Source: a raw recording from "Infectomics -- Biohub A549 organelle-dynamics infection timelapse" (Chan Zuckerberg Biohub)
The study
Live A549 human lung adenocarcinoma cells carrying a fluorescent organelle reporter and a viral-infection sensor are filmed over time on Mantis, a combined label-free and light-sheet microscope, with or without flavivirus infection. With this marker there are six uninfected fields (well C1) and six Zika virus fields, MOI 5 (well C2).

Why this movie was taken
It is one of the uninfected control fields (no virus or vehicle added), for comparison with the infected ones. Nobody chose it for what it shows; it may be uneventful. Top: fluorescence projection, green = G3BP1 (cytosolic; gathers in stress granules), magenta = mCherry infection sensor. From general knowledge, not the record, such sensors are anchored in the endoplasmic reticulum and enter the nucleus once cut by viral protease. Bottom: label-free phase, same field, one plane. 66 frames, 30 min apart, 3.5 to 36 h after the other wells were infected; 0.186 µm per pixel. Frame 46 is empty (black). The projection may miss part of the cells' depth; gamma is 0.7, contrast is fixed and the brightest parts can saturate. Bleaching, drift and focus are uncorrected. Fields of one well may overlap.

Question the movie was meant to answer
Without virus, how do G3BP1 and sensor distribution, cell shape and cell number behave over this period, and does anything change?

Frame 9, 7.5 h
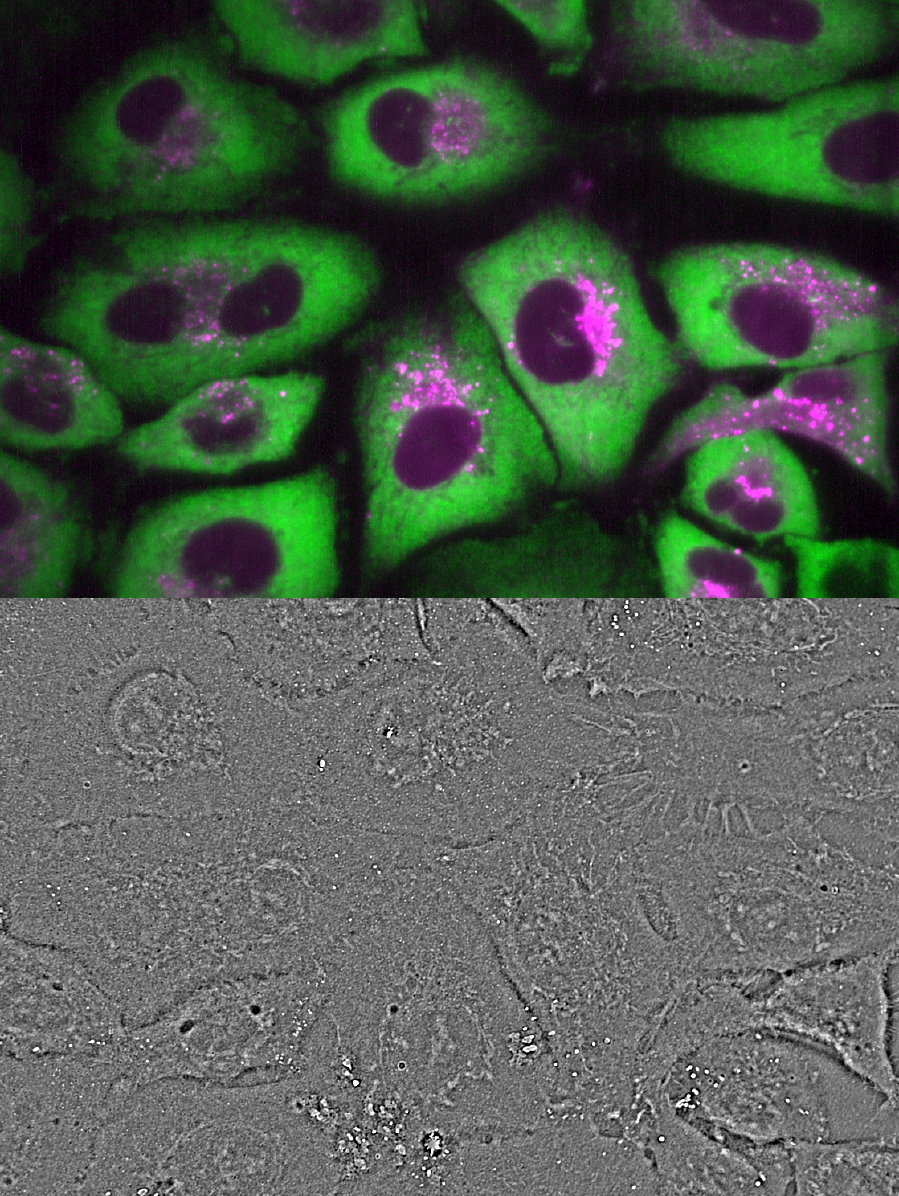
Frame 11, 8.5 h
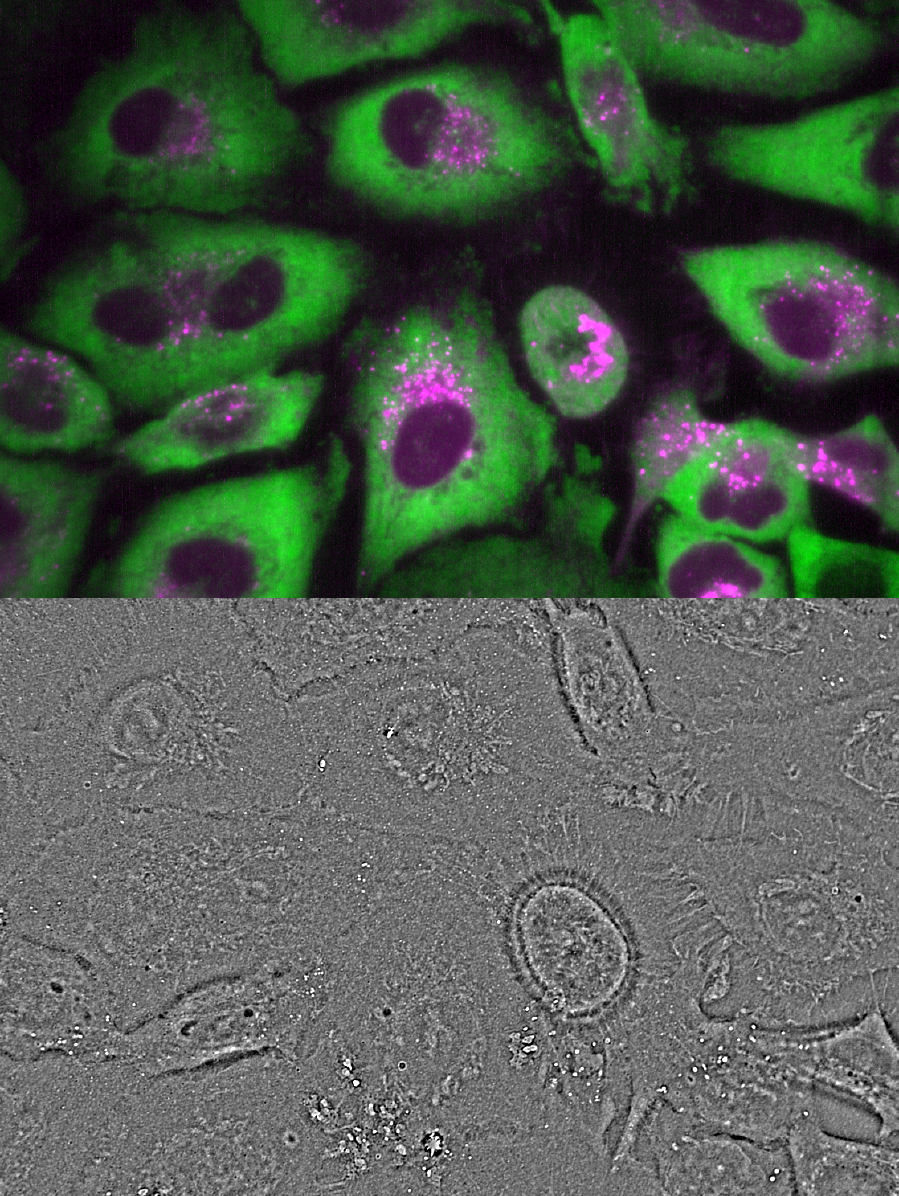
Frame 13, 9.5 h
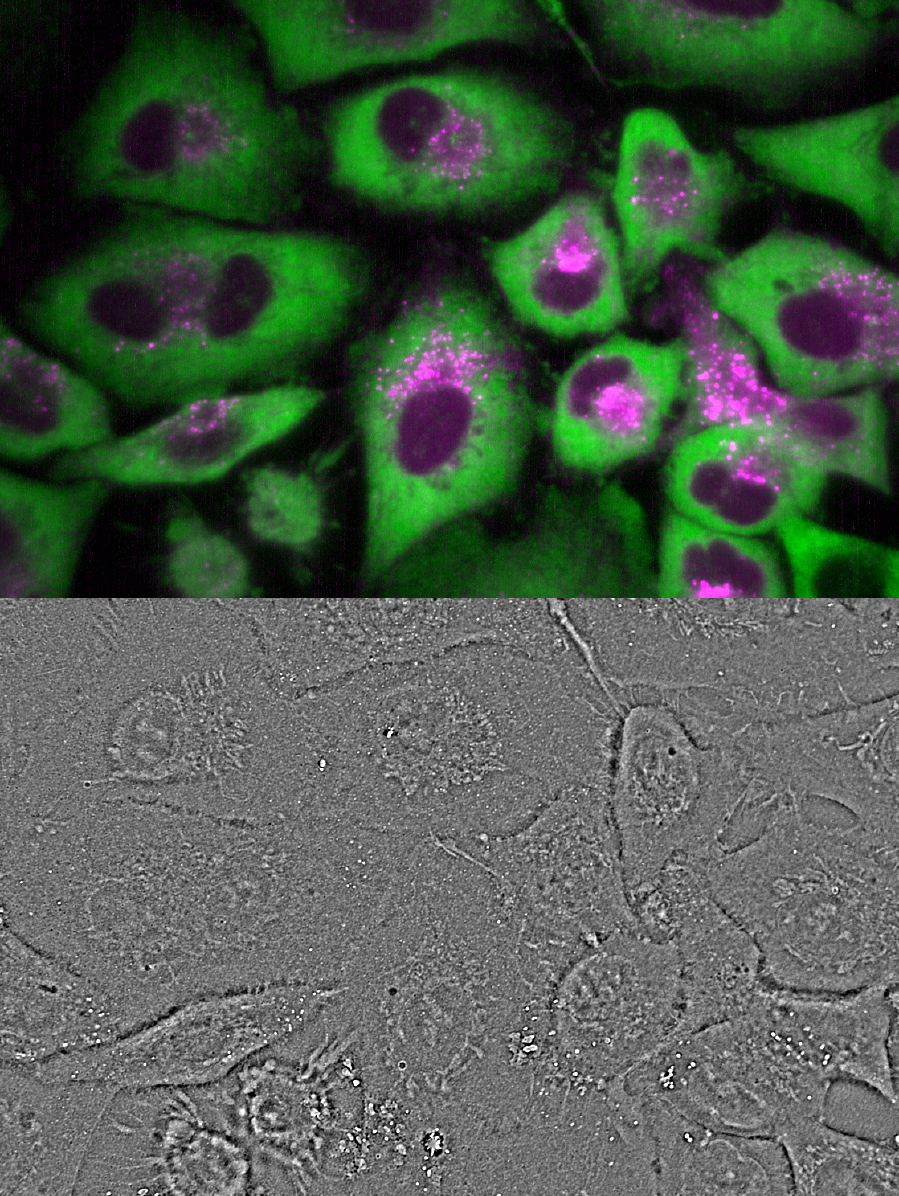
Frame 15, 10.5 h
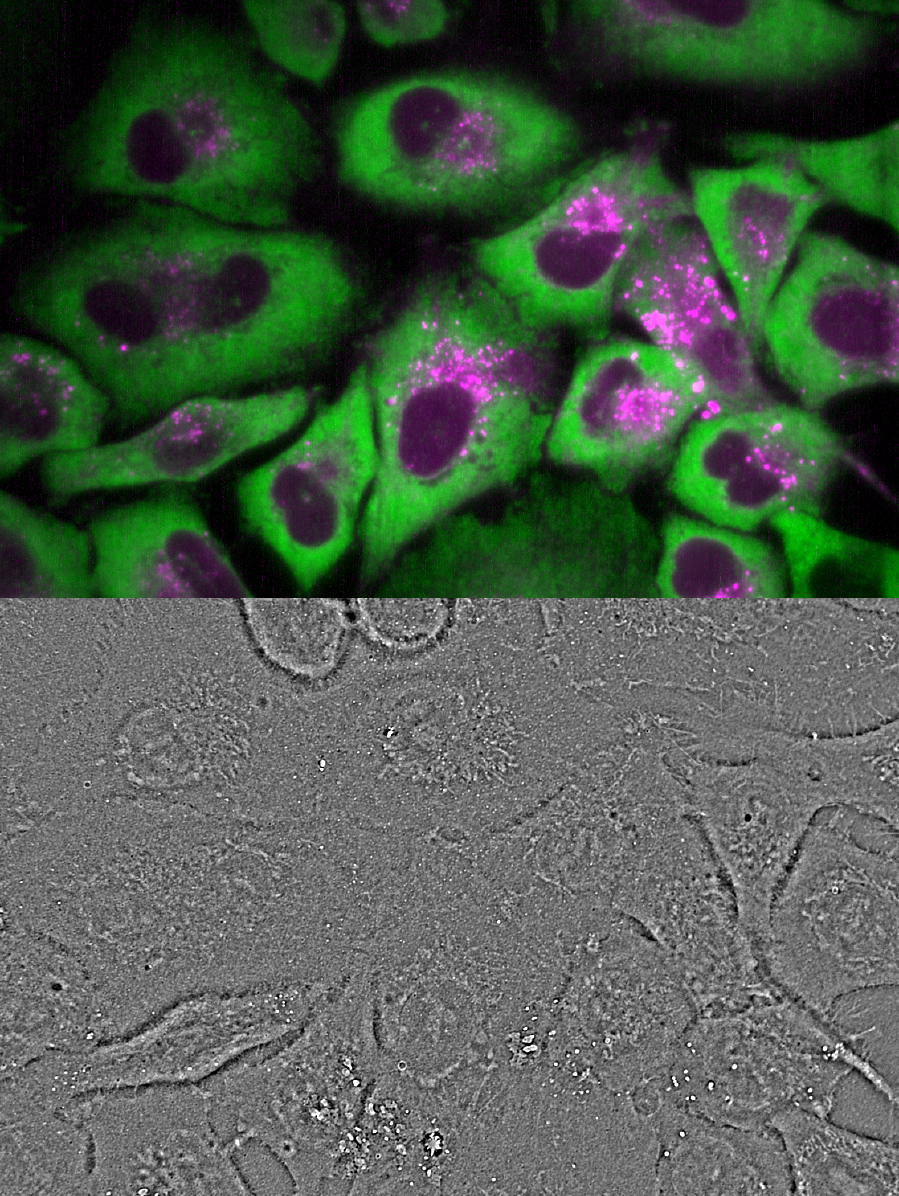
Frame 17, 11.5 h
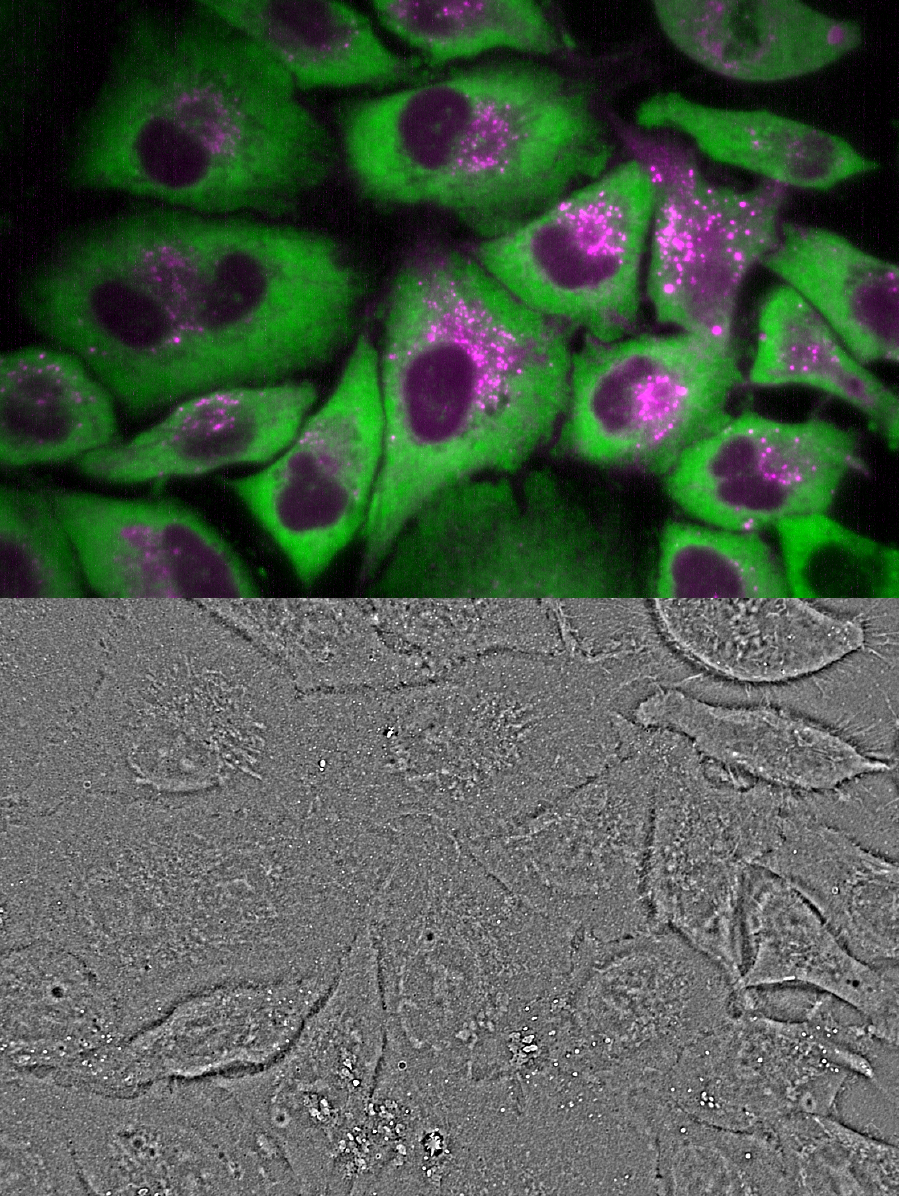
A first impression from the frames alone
The post-mitotic cell with a multilobed nucleus completes a normal-length cycle and divides, and one of its daughters is lobed again. This nucleus was two-lobed at 7.5 h and looked like three bodies at 13.0 h, then became one notched shape by about 22-23 h. Tracking shows that it is the cell entering mitosis at 33.5 h, a link the notes did not state. Its interval of about 27 h matches that of the smoothly nucleated central daughters. Lobing therefore did not stop or visibly delay the cycle. A549 cells have wild-type p53, so gross missegregation might be expected to arrest the cell, and on-time division favours a shape defect over major aneuploidy, without excluding mild aneuploidy. A daughter becomes lobed around its puncta at 35.5 h, which raises the guess that the tendency passes through division, perhaps via lamina state or crowding by organelles.

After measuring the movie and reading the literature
Lobed nucleus still divides on time
One lung cancer cell whose nucleus stayed lobed for many hours after birth divided again 27 hours later, the same interval as two neighbours; lobed nuclei were common in newborn cells here and did not clearly pass from mother to daughter.

Three tests that the wider claim needs could not be run: an unselected count of lobed cells that do not divide, a DNA or lamin label, and a p53/p21 readout. The cause of lobing is untested.

What is seen: a cell at lower right divides at 6.5 h. Its upper daughter has two lobes, then three apparent bodies at 12-13.5 h, then one notched nucleus. Following it shows no swap, and it is in mitosis at 33.5 h, an interval of 27.0 h (1 cell). Both central daughters also took 27.0 h (2 of 2). The observation holds.

The comparison needs correcting. The central "smooth" daughters were kidney- or C-shaped for about 5 h after birth, one with a notched or flat face much longer. The lobed cell differs in persistence: solidity 0.86-0.88 at 11.5-20 h, against 0.89-0.93 in one central cell, which reached 0.97 by 20.5-25 h. A cruder threshold did not separate them.

Altogether 5 of 5 scored lobed cells, in 4 of 5 fields of one well, later divided, but they were chosen because they divided. In one sister pair, one nucleus oval early and one notched for over ten hours, both divided after about 25 h. Against a general rule, one lobed cell in C_1_000000 was undivided about 25.5 h after birth, as was its less lobed sister, and a two-lobed or binucleate cell in the main movie never divided. So lobing does not prevent division; whether it sometimes delays it is open.

The guess that lobing is passed on is not supported. By eye, 5 of 9 daughters of lobed mothers were lobed at 2-4 h, against 11 of 12 of smooth mothers. Scoring was unblinded and mother shape often known only just before mitosis. Automated solidity of daughters overlapped and failed in places. The lobed granddaughter is seen for 2.5 h only, when lobing is common.

On-time division says little about chromosomes. Projection could make one folded nucleus look like three bodies; it could not create the two mitoses. The bodies rejoin, but a mild segregation error is not excluded.

Likeliest account (inference): nuclei re-form around nearby organelles and smooth at varying rates. The nearest opened paper, PMC4350100, links G1 lobulation to faulty envelope reassembly after YB-1 loss; PMC13327547 shows progerin lobulation after mitosis. What remains is one natural case followed to its next division. The record does not mention it. Mostly ordinary; in this well, lobing alone occurs without virus.

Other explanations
1. Heritable tendency to lobing, about 6%. Daughters lobed or notched at about 2-4 h, scored by eye and unblinded: lobed mothers 5 of 9 (A1 1/2, C_1_000000 three-lobed 0/2, lower-left 0/1, C_1_001001 2/2, C_1_001000 2/2); smooth mothers 11 of 12 (main mother A 2/2; C_1_000000 frame 2-3 1/2, two cells at frame 52 4/4, frame 58 2/2; C_1_002001 frame 33 2/2). The difference runs against inheritance. Favouring it: both C_1_001000 daughters were still notched late. Limits: mother shape is mostly known only shortly before mitosis, when nuclei round up (A1 itself was nearly round then), so the comparison is weak. Main mother B was not scored.
2. Segregation error, micronuclei or multinucleate state in A1, about 10%. For: three bodies at frames 18-21. Against: they rejoin into one outline and the cell divides. Not excluded without a DNA label; p53 arrest after missegregation is not universal, so timing is weak evidence.
3. Lobing delays the cycle in some cells, not captured here: about 15% and compatible with the undivided lobed cells above.
4. Tracking swap, below 1%.
5. Projection: a projection of unknown depth can make a folded nucleus look like separate bodies, and organelles over a nucleus can deepen notches. It could have produced the three-body look, but not the two mitoses or the 27 h interval.

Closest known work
Nearest opened: PMC4350100 (passages). YB-1 knockdown gives lobulated nuclei in G1 through faulty envelope reassembly; it cites low-dose paclitaxel doing the same. Same: lobing arises on mitotic exit. Differs: knockdown, cells arrest in G1, and lobulated nuclei are called hardly observed except in aged cells or mobile types such as myeloid and cancer cells. What is left as new: one naturally lobed A549 nucleus followed from birth to its next division.
PMC13327547 (passages opened): progerin lobulation needs passage through mitosis; fewer than 3% misshapen without induction. Differs: progerin; no cycle timing in the passages read.
PMC7290758 (opened for shape words and A549, no match; abstract): Golgi-centrosome association over the cycle; nuclear shape not found.
PMC2222239 and PMC10822581 (abstracts only): nuclear-shape inheritance in yeast; toroidal nuclei as a chromosomal-instability marker.

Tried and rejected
Automatic solidity: a check leaked into the green-dim zone and showed no separation of A1 from B2; a check collapsed; a check worked for A1 and B2 but failed for A2 and B1. One-shot solidity of daughters: smooth mothers' daughters 0.81-0.96 (n = 12, including B1 and B2), lobed mothers' 0.85-0.97 (n = 7), largely overlapping; several contours leak, and both seeds on A1's daughters failed, so it decides nothing. The counts by eye replace it but are unblinded. Literature searches on inheritance, centrosome indentation and A549 missegregation timing found no direct match.

